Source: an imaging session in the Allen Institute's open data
# Inhibitory cells in visual cortex hold an imprint of the grating while a novice mouse drifts in and out of its task

This mouse could not keep at her task for long. For a few minutes she would stand at the water spout and lunge at it about every four seconds. Then she would give up and run, until a free drop of water often brought her back. The inhibitory neurons of her primary visual cortex followed all of this. Nearly every cell rose with the lunges, and almost three quarters were more active during the runs.

Underneath those swings lay a lasting record of the screen. More cells distinguished two horizontal gratings from each other than distinguished horizontal from vertical, although few consistently told two vertical gratings apart. The difference between the horizontals formed a map across the cortex and lasted at least 20 s while the image stayed up. It probably reflects where the light and dark bars fell on the retina.

## The circuit and the experiment

Inhibitory neurons control when, and how strongly, the excitatory cells of cortex fire. Other work divides them into families. Parvalbumin cells inhibit cell bodies, somatostatin cells inhibit dendrites, VIP cells mainly inhibit other inhibitory cells, and Lamp5 cells, which include neurogliaform cells, are common near the surface. Here all families carried the calcium indicator jGCaMP8s, so any assignment of a cell to a family is a guess.

The recording followed 760 cells for an hour, about 11 times a second, in one adult female mouse, head-fixed on a running wheel. They lay in eight planes, each 400 µm wide, at nominal depths of 46 to 275 µm, spanning roughly layers 1 to 3. Activity is given as ΔF/F, the percentage by which a cell's fluorescence exceeds its baseline, and differences are given in percentage points.

The mouse was at an early stage of learning to report visual changes. A grating, stationary in the standard protocol, stayed on the screen, typically for 11 s and at most for 81 s, then turned by a right angle. A prompt lick earned water, and premature licks postponed the change. There were four gratings: 0° and 180°, taken here to be vertical, and 90° and 270°, taken to be horizontal.

Of 235 changes, she hit 99, missed 122 and received free water on 14. She was partly guessing and partly looking. Of 121 changes that arrived while she was in her licking rhythm, she answered 93 within a second. The rhythm alone predicts 56.

## Most cells prefer running, and a superficial minority opposes them

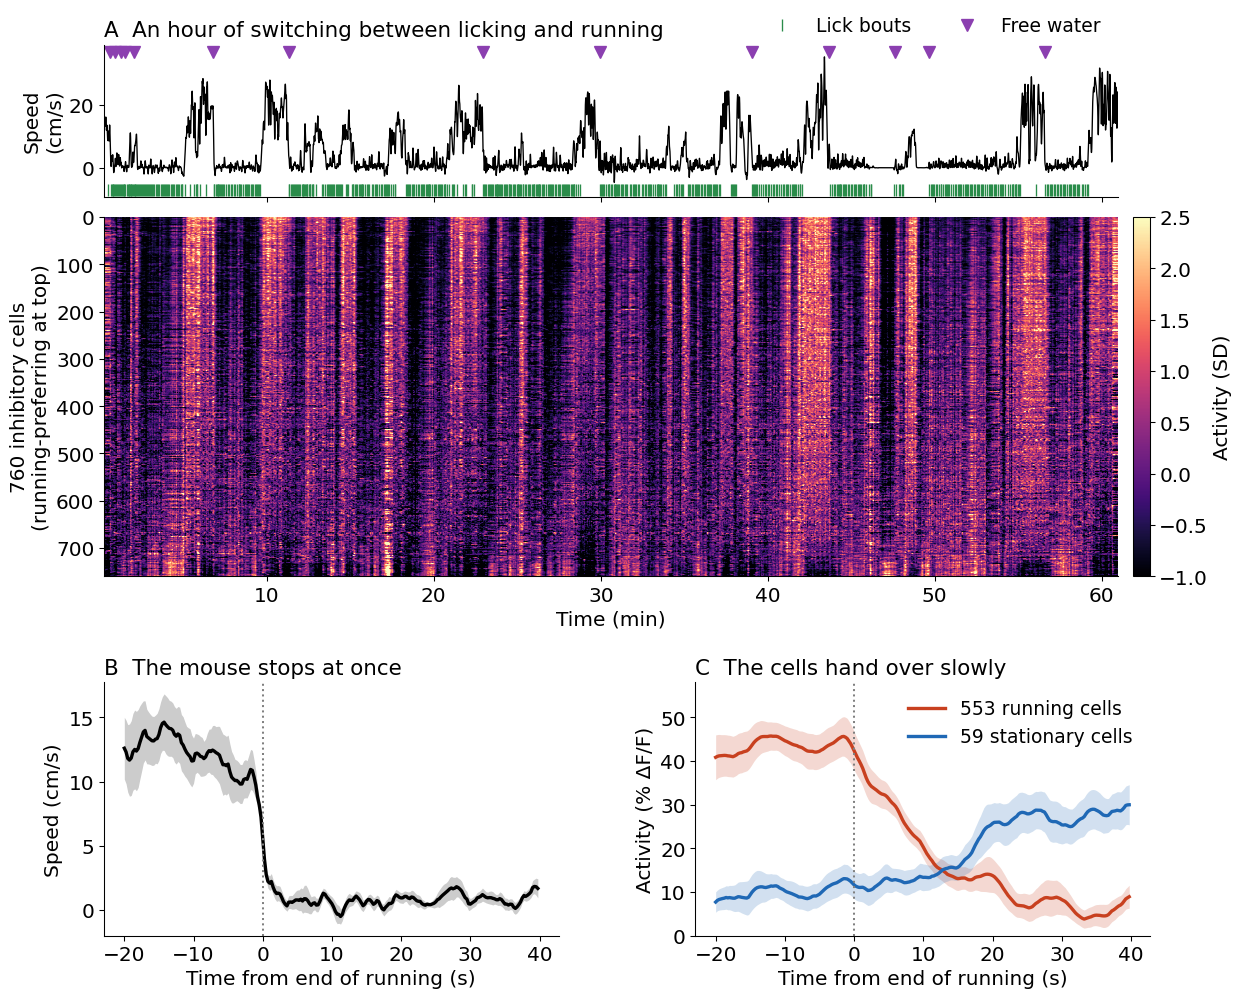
The mouse spent 65% of the task in licking spells, 23% in running spells and 3% at complete rest. After ten misses in a row she received free water. This happened nine times, and eight of those times she hit the very next change.

The inhibitory population was more active when she was off task and running (panel A). Its mean signal was 37% during running and 17% during licking. Of the 760 cells, 553 (73%) reliably preferred running. These "running cells" averaged 45% during runs, 16% during licking and 10% at rest. The difference appeared in every quarter of the hour. Because she almost always ran when she quit, disengagement and locomotion cannot be fully separated. The low activity in her two minutes of rest suggests that locomotion, or its accompanying arousal, is what counts.

Another 59 cells did the reverse, averaging 10% during runs, 31% during licking and 41% at rest. Thirty-five of these "stationary cells" lay in the top three planes, where they made up 11% of the population. They fluctuated together, with a typical pairwise correlation of 0.54, against 0.46 among superficial running cells and 0.29 for superficial cells in general. Their suppression was real: in 34 of the 35, raw fluorescence fell during running, although the neuropil, the surrounding mesh of inhibitory axons and dendrites, generally brightened. Only 7 of the 24 deeper stationary cells passed that test, so the deeper group is doubtful.

Running is known to excite VIP, somatostatin and parvalbumin cells during visual stimulation (Pakan and colleagues, 2016, eLife). Some subtypes instead prefer quiet states, including a neurogliaform subtype and a layer 1 VIP type, and quiet-preferring subtypes express more inhibitory acetylcholine receptors (Bugeon and colleagues, 2022, Nature). The superficial stationary cells could be such a type, turned down by the same acetylcholine that turns their neighbours up.

## The circuit takes twenty seconds to finish stopping

Across 12 endings of a run, the mouse stopped within a second or two (panel B). The running cells needed about 7.5 s to fall halfway. The stationary cells hardly moved for ten seconds and reached their halfway point at about 17 s (panel C). Single stops varied widely around these averages. The seven runs ended by free water, whose timing the mouse did not choose, gave delays of 8 to 9 s and 13 to 19 s, depending on how the stop is timed.

The indicator cannot explain this lag, since the population's response to a grating change fell by half in about half a second. The mouse therefore began each licking spell with a cortex still partly set for running.

Water arrived around nine of the 12 stops, and it seems to hold the superficial stationary cells down in its own right. On 83 hits well clear of any run, they fell from 36% to 25% within a few seconds, whereas 21 changes missed while she stood in place lowered them by only about 2 points. Over 43 long waits after a reward, they climbed from 19% to 40% by about 16 s, and did so under all four gratings. Even so, both delays after running remained when water and licking were allowed for.

In other experiments, cholinergic axons in cortex quieten slowly after walking ends, in step with the pupil (Reimer and colleagues, 2016, Nature Communications). A lingering cholinergic signal is one possible cause here, although neither it nor the pupil was measured. The circuit gave no reliable warning of the opposite switch: running cells rose beforehand in 9 of 12 departures, which chance could produce.

## A lunge at the spout lifts the cells more than the stimulus does

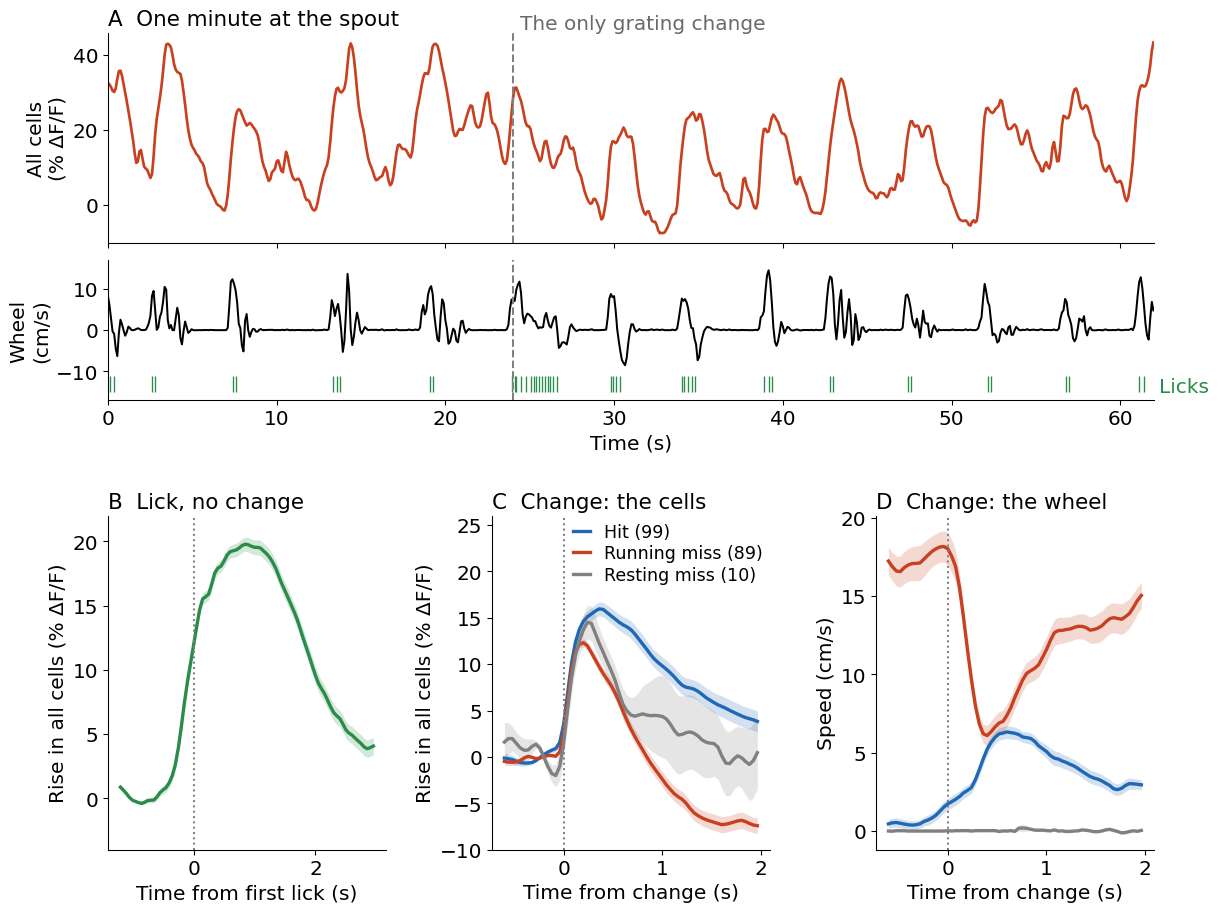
While waiting for a change, the mouse produced bouts of about three licks at a median interval of 4.3 s. The bouts came with a brief forward push on the wheel, so the whole act is called a lunge here. The inhibitory population rose and fell with this rhythm in front of an unchanging screen (panel A).

Across 286 unrewarded lunges far from any change, 730 cells (96%) were excited and only 13 were suppressed. Activity began to climb with the wheel, about 0.3 s before the first lick, and peaked 0.85 s after that lick at 20 points (panel B). The grating change, the event she was supposed to detect, produced a peak of 14 points. That response rose more steeply but was briefer, staying above half its height for 0.7 s against 2 s for a lunge.

A lunge was not simply a short run. A cell's response to lunges was unrelated to its preference for running, with a rank correlation of zero. Even 55 of the 59 stationary cells were excited. Movement therefore seems to reach these cells in two ways: a fast signal that lifts almost all of them, and a slow one that splits them into opposing groups.

Movement of the brain under the microscope should brighten some cells and dim others, so it fits poorly with such a one-sided result. Cell bodies and neuropil brightened by the same proportion, about 13%, however, so some shared optical contribution cannot be excluded. The tongue was probably not essential, because nine wheel movements without licks produced nearly as large a rise. A plausible source is motor or arousal input, delivered directly or through local excitatory cells.

## Missed changes still reach the cortex, and the legs

A grating change excited 613 cells (81%) and suppressed a few dozen. The population peaked after a quarter of a second. Over the first 0.2 s, its rise was about 10 points whether the mouse went on to hit, missed while running or missed while resting (panel C). That constancy is striking because the starting level was 10% before hits and 39% before running misses. On average, the visual volley was added to the background rather than multiplied by it. In the deepest two planes it even shrank during running, from 18 to 13 points. Across the population, hits and misses diverged only afterwards, as her movements diverged.

The wheel shows that many missed changes were in fact detected (panel D). On the 89 misses during running, her speed fell from 17 to 7 cm/s within about half a second, and she slowed on 83 of them. At other moments in the same runs, average speed held steady. She then picked up speed again, usually without licking. Whether this braking was a startle or the beginning of a learned response is unknown. Either way, these misses look like failures to act on a signal that had arrived.

Cells divided the work between vision and state. The quarter of cells most boosted by running responded to a change with only 5 points, against about 17 for the quarter least boosted. The same ordering held on hits alone, so braking does not explain it. The probable basis is a graded difference in input, with some cells dominated by thalamic and local visual excitation and others by neuromodulators.

## Two gratings of one orientation leave different maps

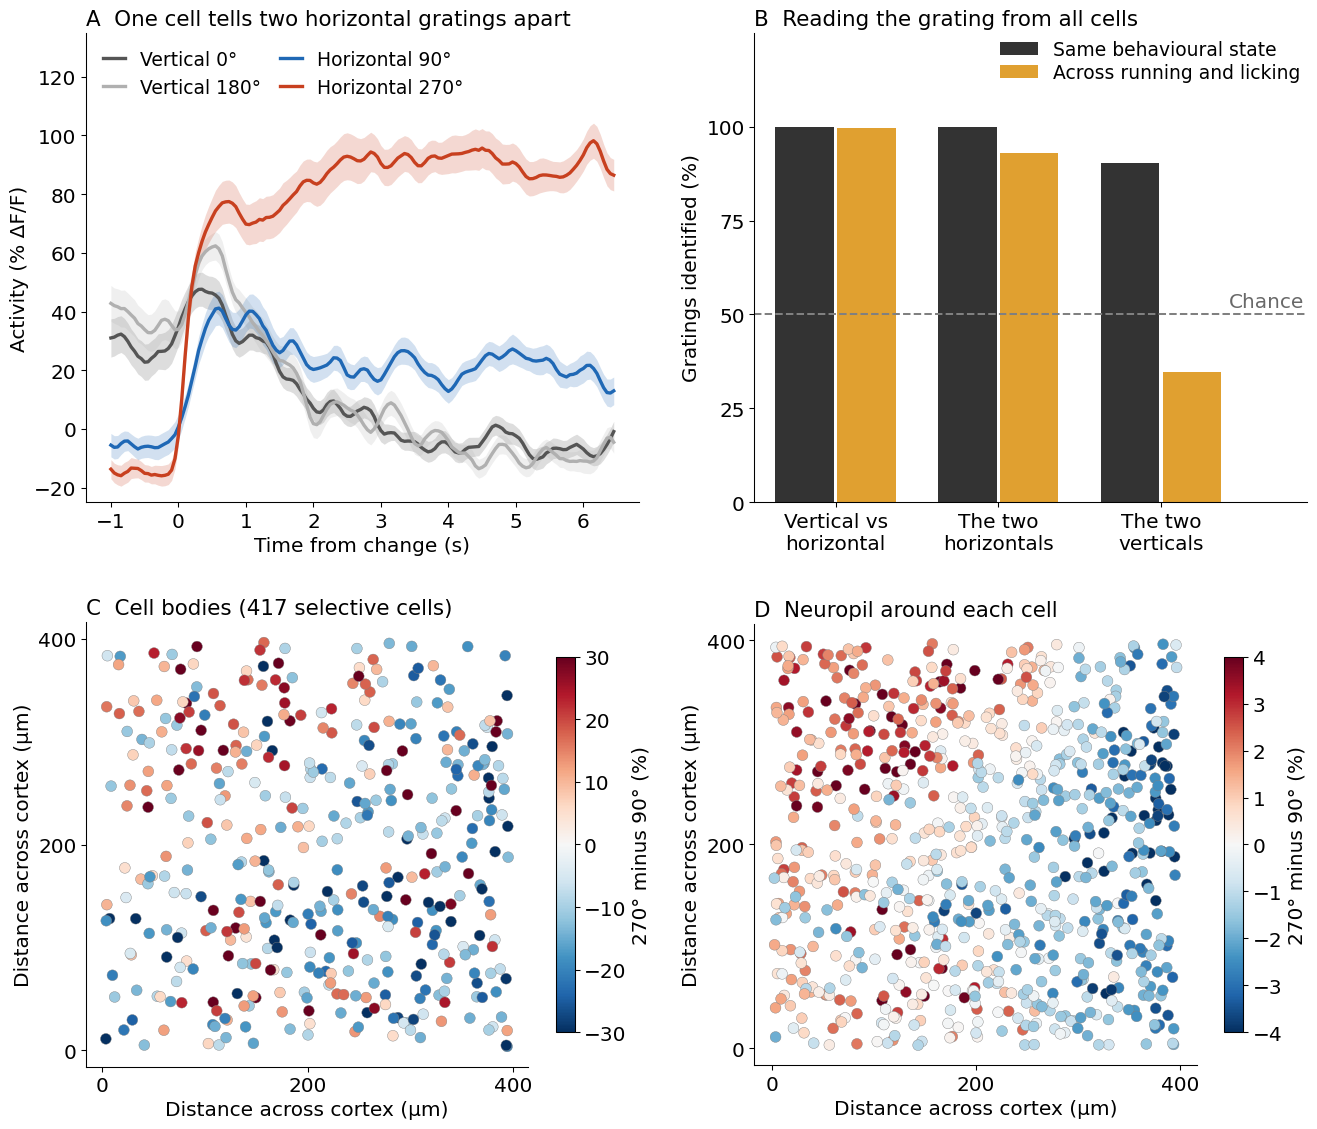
Turning a grating through 180° leaves its orientation unchanged, so a pure orientation detector should treat 90° and 270° alike. Many of these cells did not. One cell at 244 µm held a signal of 90% under the 270° grating, 21% under the 90° grating and about zero under either vertical (panel A).

Between two and six seconds after a change, and allowing for running, licking and reward, 417 cells (55%) distinguished the two horizontal gratings. Shuffling the gratings' identities typically yielded none. Fewer cells, 312 (41%), distinguished horizontal from vertical, and only about two thirds of those ranked both gratings of one orientation above both of the other. The two properties were arranged differently in depth. Orientation preference rose from 30% of cells in the top three planes to 63% in the deepest two. Sensitivity to which horizontal grating was present was common throughout, at 54% and 60%.

The population identified the horizontal grating correctly on all 117 presentations, each judged from a pattern learned on other trials. The pattern outlasted the onset response by far. It still gave the right answer on all 18 presentations that could be tested 20 to 24 s after the change.

This preference had a geography. The neuropil generally favoured 270° on one side of the field and 90° on the other, a few hundred micrometres away, and the gradient ran the same way in all eight planes (panel D). Cell bodies followed it loosely (panel C). From one end of the gradient to the other, the share of selective cells favouring 270° fell from 54% to 20%. Stray neuropil light is an unlikely explanation. The cells' own differences were typically 6.5 times as large, and the gradient was clearest in the brightest cells.

The displayed images were not available, so the cause is an inference. Rotating a grating by 180° can swap its light and dark bars. Visual cortex holds a map of the retina, and a patch that faces a light bar under one grating would face a dark bar under the other. Inhibitory cells are generally thought to pool input from many neighbours. In the mouse, those neighbours prefer assorted orientations but view nearly the same place. Pooling would thus blur orientation while preserving local light and dark, provided that light-driven and dark-driven inputs do not cancel.

## The horizontal imprint is stable, but the vertical one shifts with behaviour

Most preferences held through the hour, even though raw fluorescence drifted up by about a fifth. Between its two halves, the cells' preferences correlated at 0.86 for the horizontal pair, 0.81 for orientation and 0.88 for running. Of 322 cells that distinguished the horizontals in the first half, 305 leaned the same way in the second, and almost none reliably reversed.

The vertical pair was the exception. Over the whole session only about one cell in ten distinguished 0° from 180°. Yet the population told them apart with 98% accuracy within running spells and 82% within licking spells. The trouble was that it used different patterns in the two states. A pattern learned in one state scored only 35% in the other (panel B), falling below the 50% expected from guessing mainly in the second half of the hour. The same transfer scored 93% for the horizontal pair and over 99% for orientation.

The vertical pattern during running involved about 210 cells and was itself durable, scoring 95 to 100% from one half of the session to the other. During licking it was weak and drifted, scoring near chance across halves.

Eye position offers a simple explanation. Head-fixed mice move their eyes mainly horizontally, and do so when they try to move their heads (Meyer and colleagues, 2020, Current Biology). A sideways shift slides the eye along horizontal bars and changes little. It carries vertical bars onto new parts of the retina. If this mouse held one gaze while running and other, less consistent ones at the spout, cells with perfectly fixed receptive fields would behave just like this. No eye record was available, so this remains a guess.

## Cells that barely follow the screen, and cells that break the pattern

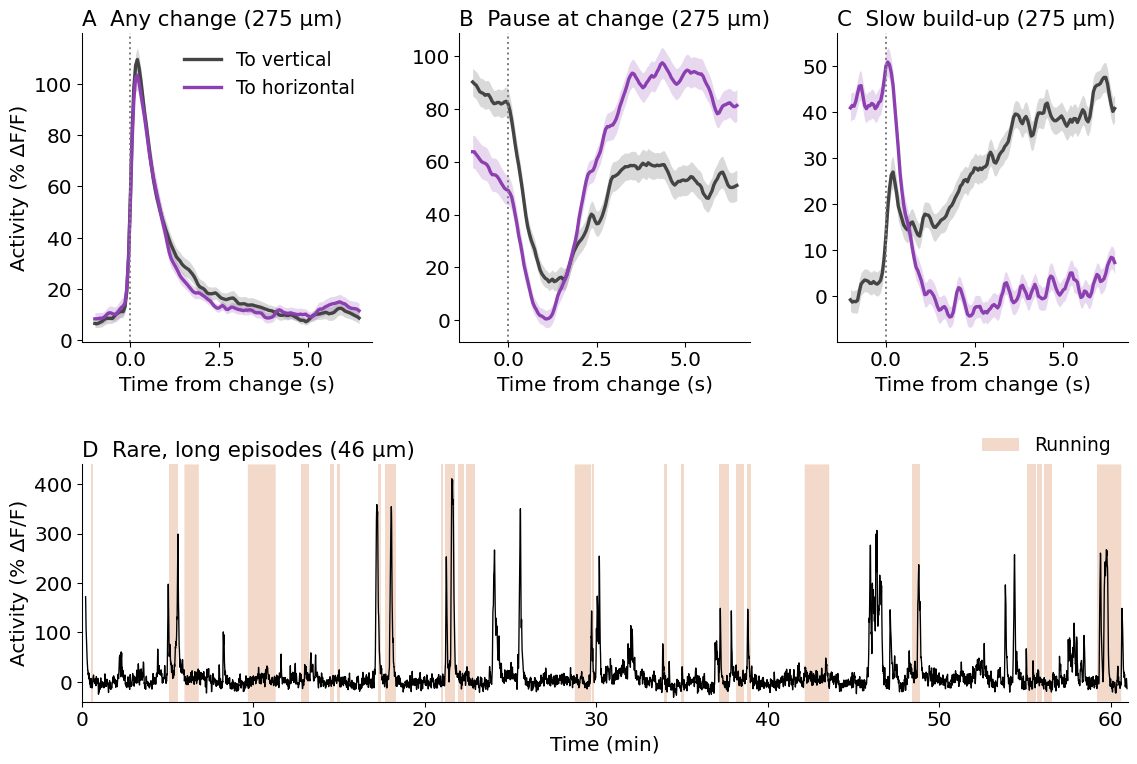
Only 34 cells (4%) showed neither a prompt response to changes nor a clear preference among the gratings. They were far from silent. Thirty-three were running cells, and the group's median boost from running was 42 points, against 13 in the rest of the population. About two thirds lay in the top three planes. They appear to be the extreme of the division between visual and state-driven cells, but they were not cut off from the screen. About three quarters sagged a second or two after a change, most deeply when the mouse braked. Together they still identified the horizontal grating about 65% of the time.

Several of the oddest cells sat in the deepest plane. One was an almost pure change detector (panel A). It rose by more than 20 points on 92% of changes, responded about equally to all four gratings and kept no lasting preference. Broadly pooled, quickly adapting excitation, as expected of a parvalbumin cell, would produce this.

Two cells about 170 µm apart did the opposite. A second after a change they had dropped by 58 and 38 points (panel B shows the first), and the drop was plain in their raw fluorescence. Both also sat out the surge during lunges, yet both were more active during sustained running. They may be prime targets of other inhibitory cells. Pausing was not a general response to surges, however, since two other deep cells dropped by about 40 points at changes but were strongly excited by lunges.

Another cell gave a small transient at any change and then, under vertical bars only, built from 16% at one second to 41% at about six (panel C). Facilitating excitatory synapses, a known feature of somatostatin cells, could contribute, as could gradual release from inhibition.

Near the surface, one cell stayed close to baseline most of the time but erupted at intervals throughout the hour (panel D). It had 19 episodes above 100% that lasted more than three seconds. The longest ran for 35 s and the largest reached about 400%. They came both during runs and while the mouse stood in place, and several long runs passed without one. They resemble the persistent firing described in some neurogliaform cells. But the rest of the population was also raised at these times, at 39% against 22%, so the cell may simply have a high threshold for a shared drive.

## What this session suggests

In this one novice mouse, the inhibitory cells of the upper visual cortex carried at least four signals together: a slow record of recent running, a pulse with each lunge, a brief volley at each change and a lasting imprint of the image. The two movement signals were larger on average than the response to the change, yet orientation stayed readable throughout. Most of her misses seem to reflect disengagement rather than a failure to see, since both her inhibitory cells and her legs registered the changes she let pass while running.

